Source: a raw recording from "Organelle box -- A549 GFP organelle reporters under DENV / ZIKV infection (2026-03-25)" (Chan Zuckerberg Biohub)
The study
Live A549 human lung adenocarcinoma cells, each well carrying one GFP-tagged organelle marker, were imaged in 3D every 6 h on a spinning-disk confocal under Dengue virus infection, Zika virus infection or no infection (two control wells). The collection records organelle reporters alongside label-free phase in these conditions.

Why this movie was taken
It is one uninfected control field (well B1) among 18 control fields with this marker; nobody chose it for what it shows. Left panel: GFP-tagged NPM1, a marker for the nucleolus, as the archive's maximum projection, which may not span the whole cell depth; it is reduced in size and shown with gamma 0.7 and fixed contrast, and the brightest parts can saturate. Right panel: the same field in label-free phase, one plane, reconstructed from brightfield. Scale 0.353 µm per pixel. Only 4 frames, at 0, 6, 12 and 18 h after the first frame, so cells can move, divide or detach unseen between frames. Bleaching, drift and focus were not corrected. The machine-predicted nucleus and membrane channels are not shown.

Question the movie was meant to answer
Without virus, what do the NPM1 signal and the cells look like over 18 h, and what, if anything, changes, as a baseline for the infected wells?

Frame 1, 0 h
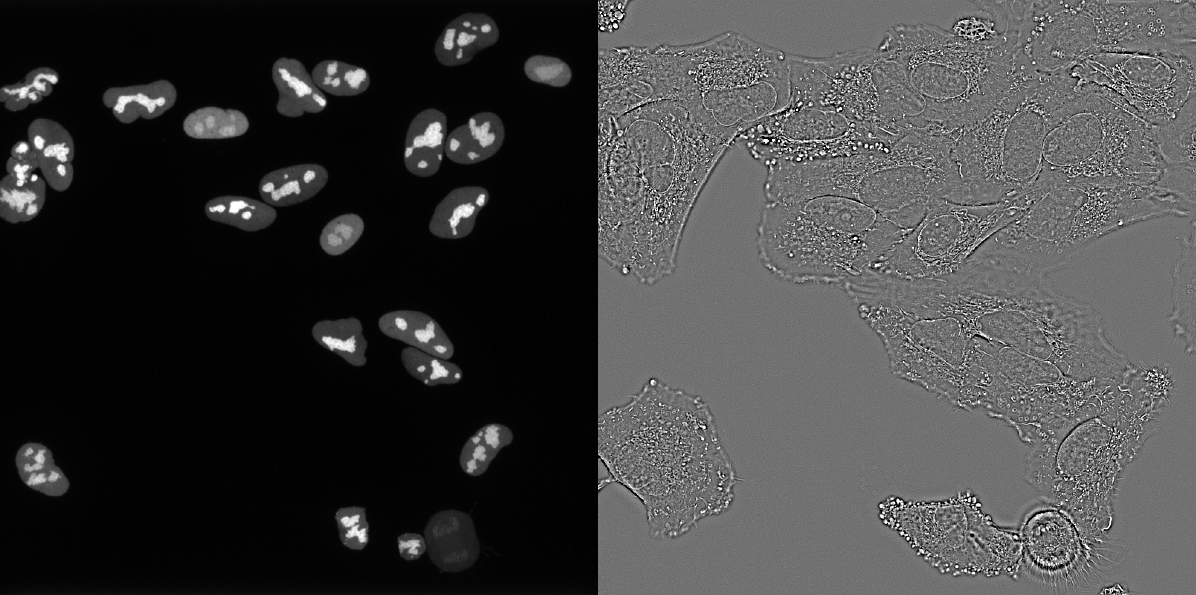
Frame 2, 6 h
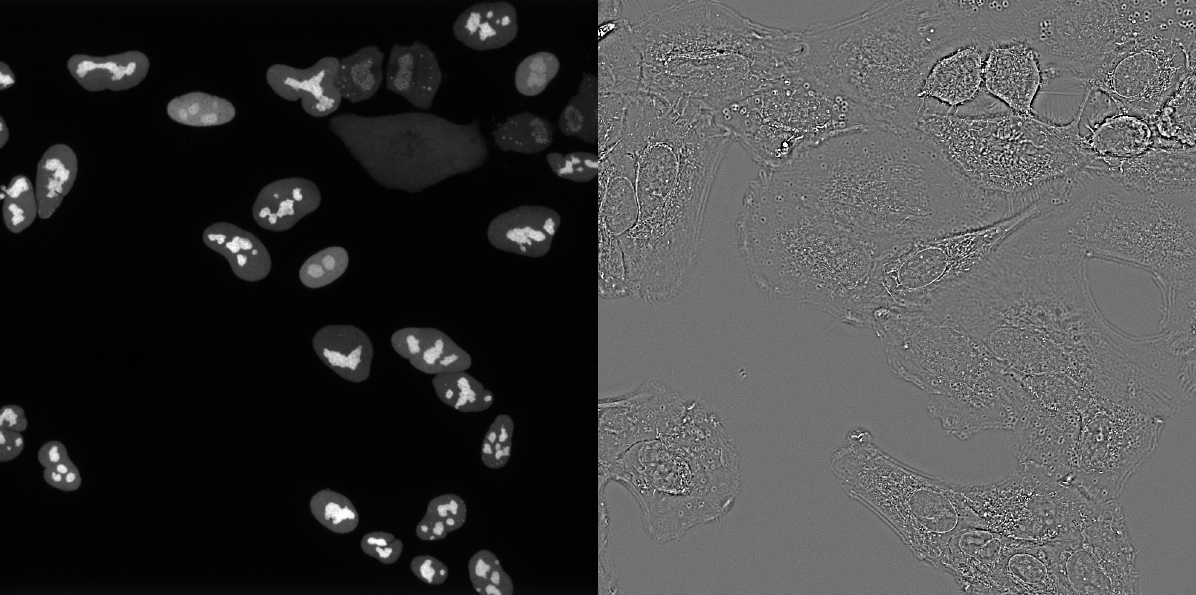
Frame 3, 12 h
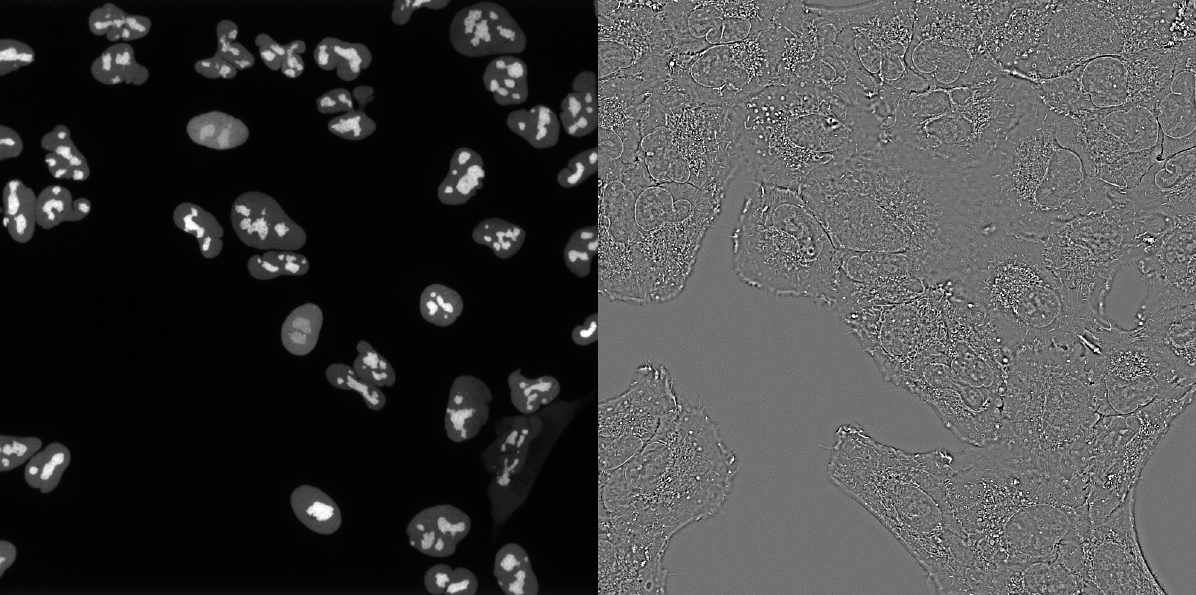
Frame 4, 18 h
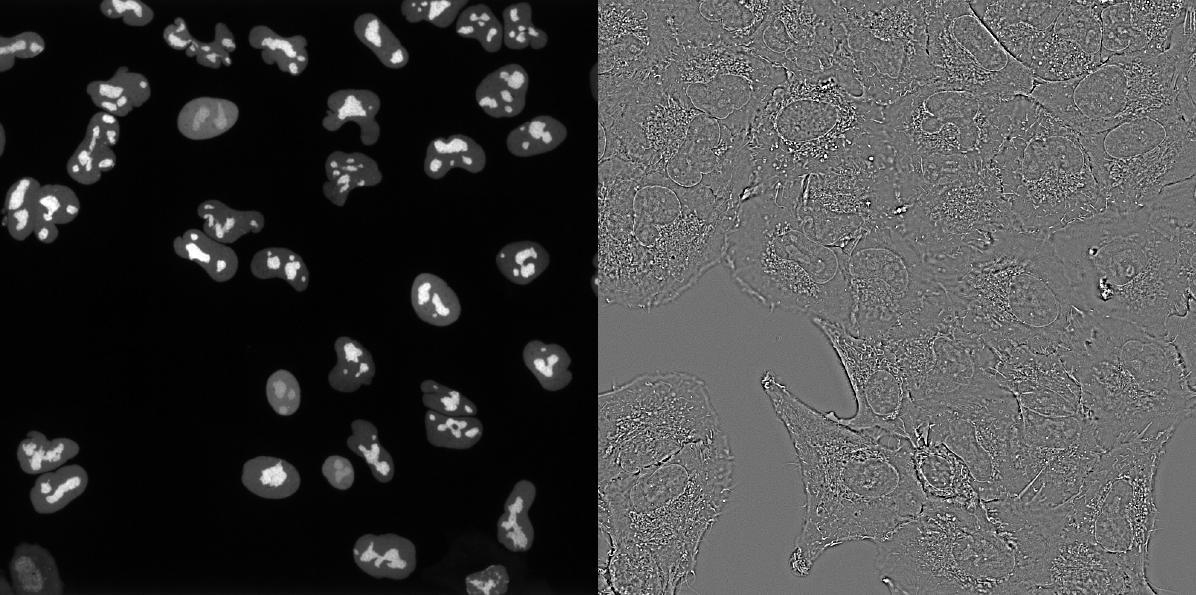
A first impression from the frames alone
A discrete, persistent class of cells with weak nucleolar NPM1 and a bright nucleoplasmic pool. Seen: in every frame a few nuclei hold dim nucleoli in a nucleoplasm clearly brighter than in neighbours, with no obvious intermediates. The nucleus high in the sheet has a plausible counterpart at all four times. Established: NPM1 partitions into the granular component through rRNA and arginine-rich partners, and stress releases it into the nucleoplasm. Inference: stability over 18 h without progressive rounding argues against an acute stress response. It favours a stable state, such as a truncated or misfolded reporter, altered NPM1 oligomerization, a different tagged allele, or low rRNA output. If the reporter is faulty, these cells would be false positives for nucleolar stress in the infected wells.

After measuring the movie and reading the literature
A few cells hold the nucleolar marker poorly
In uninfected lung cancer cells carrying a glowing nucleolus marker, a distinct minority has about as much marker signal per nuclear area as its neighbours but less of it concentrated in the nucleolus; the cause is untested, and an altered marker protein in some cells is the likeliest explanation.

NPM1 normally concentrates in the nucleolus and leaves a dim pool in the nucleoplasm. The cause of what follows is untested: no sequence, antibody stain or dense tracking is available.

Seen: in the main movie 11 of 99 interphase nucleus-frames have dim nucleoli in bright nucleoplasm, with ratios of 1.60-2.02 against at least 3.43 for the other 88. Across six movies from four wells the class is 40 of 471, with 6 of 471 at intermediate ratios; two components fit better than one at each of four time points taken alone. Mean reporter signal is alike at each time, though lower in the class in two fields with only 2 and 3 class nuclei. So the protein is mainly shared out differently. The gap is less clean when dim and just-divided nuclei are included: 24 of 631 objects then lie at 2-3.5.

The class occurs in both uninfected wells, so virus is not required. Maximum projection and clipping alter exact ratios, but neither would brighten nucleoplasm 1.7-fold beside normal neighbours, and clipping would narrow the gap.

Two nuclei in the main movie have plausible counterparts over all 18 h with steady ratios. Automatic short-range linking gives 8 class-to-class links where shuffling gives 1.4, but also 3 exits; two look like linking errors by eye, and one in well A1 is unresolved. Longer links give more switches, probably mostly errors. Stability is thus supported for a few cells, not proved for the class. Inheritance is suggested by two divisions and left unclear by a third.

Class nuclei are also smoother than neighbours at all four times, and the split survives among smooth nuclei. This was not in the first report, and it hints at a clone or state differing in more than its reporter.

I favour a weakly binding form of tagged NPM1 in a minority of a mixed population (about 55%). The nearest opened paper shows that GFP-B23.2, lacking the RNA-binding end, has this dual distribution, and edited populations are known to carry mixed alleles. A genuine state with all NPM1 loosely held is the main rival (about 25%); slightly fewer nucleolar pieces and the unresolved switch fit it. Contamination is about 12%; stress and cell cycle are unlikely.

What is left as new is an unplanned, discrete minority in this A549 line; I found no report of it, within a limited search. Its use is practical: in the four control fields measured, 3-24% of interphase nucleus-frames could be mistaken for NPM1-release stress, so infected-well analysis should identify them first.

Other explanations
1. A real cell state or subclone in which all NPM1 is held weakly, about 25%. For: smoother nuclei; fewer nucleolar pieces (median 2 v 3) and slightly smaller nucleolar area (300 v 335 px, p=0.04); one unresolved switch. Against: nucleolar area fraction is not different (0.279 v 0.288, p=0.51); shapes remain irregular. Label-free contrast is somewhat lower but not significantly so (3.84 v 4.58, p=0.17), from one plane and without a positive control, so it decides nothing.
2. Another line or nuclear GFP construct mixed in, about 12%. For: discrete, smooth nuclei. Against: similar mean signal would be chance. A plain H2B reporter fits poorly, since nucleoli are brighter than nucleoplasm.
3. Acute nucleolar stress, about 4%. For: stress moves NPM1 to the nucleoplasm. Against: steady ratios over 18 h in two tracked nuclei without rounding.
4. Cell-cycle phase, about 3%. For: just-divided nuclei of ordinary appearance fill part of the gap. Against: two nuclei stay 18 h; class nuclei span 855-2083 px; just-divided cells also show cytoplasmic GFP.
5. Projection, focus, saturation or excerpting, about 1%. A missed nucleolus cannot brighten nucleoplasm 1.7-fold beside normal neighbours; no class nucleolus saturates; clipping of ordinary nucleoli would shrink the gap. Projection does affect the exact ratios and could lower the measured ratio of any nucleolus lying deep in a thick nucleus.

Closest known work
Nearest: PMC3902904 (opened): in HeLa, EGFP-B23.2, lacking the RNA-binding C-terminus, is in nucleoplasm and nucleolus; EGFP-B23.1 is mainly nucleolar. Same partition; differs as a chosen, transfected isoform. Left as new: an unplanned discrete minority in an A549 reporter line, with smoother nuclei.
PMC11037917 (opened passages): edited split-mNeonGreen populations and clones carry WT, indel and mutated-tag alleles; cloning advised. Supports the mechanism's plausibility; NPM1 was not among matches read.
PMC5383266 (opened passages): GFP-tagged NPM mutants vary with subtype and endogenous NPM; often cytoplasmic, unlike here.
PMC5838202 (opened passages): nucleolar and nucleoplasmic pools of NPM1 in HeLa; not a cell class.
PMC5133708 (opened passages): stress-induced NPM1 translocation; induced, not a standing minority.
PMC11098740 (opened passages): tagged pools where compounds alter NPM1 localization; no untreated minority in passages read.
PMC5707013 (abstract only, not opened): variant R2 lacks the nucleolar localization domain.

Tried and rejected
Kept out as causes: saturation (0 of 41 class nuclei), expression level, nuclear smoothness alone (among nuclei with solidity >0.97 the split remains, 35 of 144).
Withdrawn from the first draft: that the class is shown to be inherited (2 candidate divisions for, 1 against or unclear), that nothing lies between classes (true of the main movie's interphase nuclei, not of all nuclei), and a frequency floor of 2% (it is 2/73 or 3% in controls).
Inconclusive: late-division texture (one B1 2_1 pair smoother, high-pass CV 0.11-0.13 v 0.16-0.37 in others; stage unmatched); label-free nucleolar contrast.
Infected-versus-control frequency is not claimed: fields are patchy and cells recur.

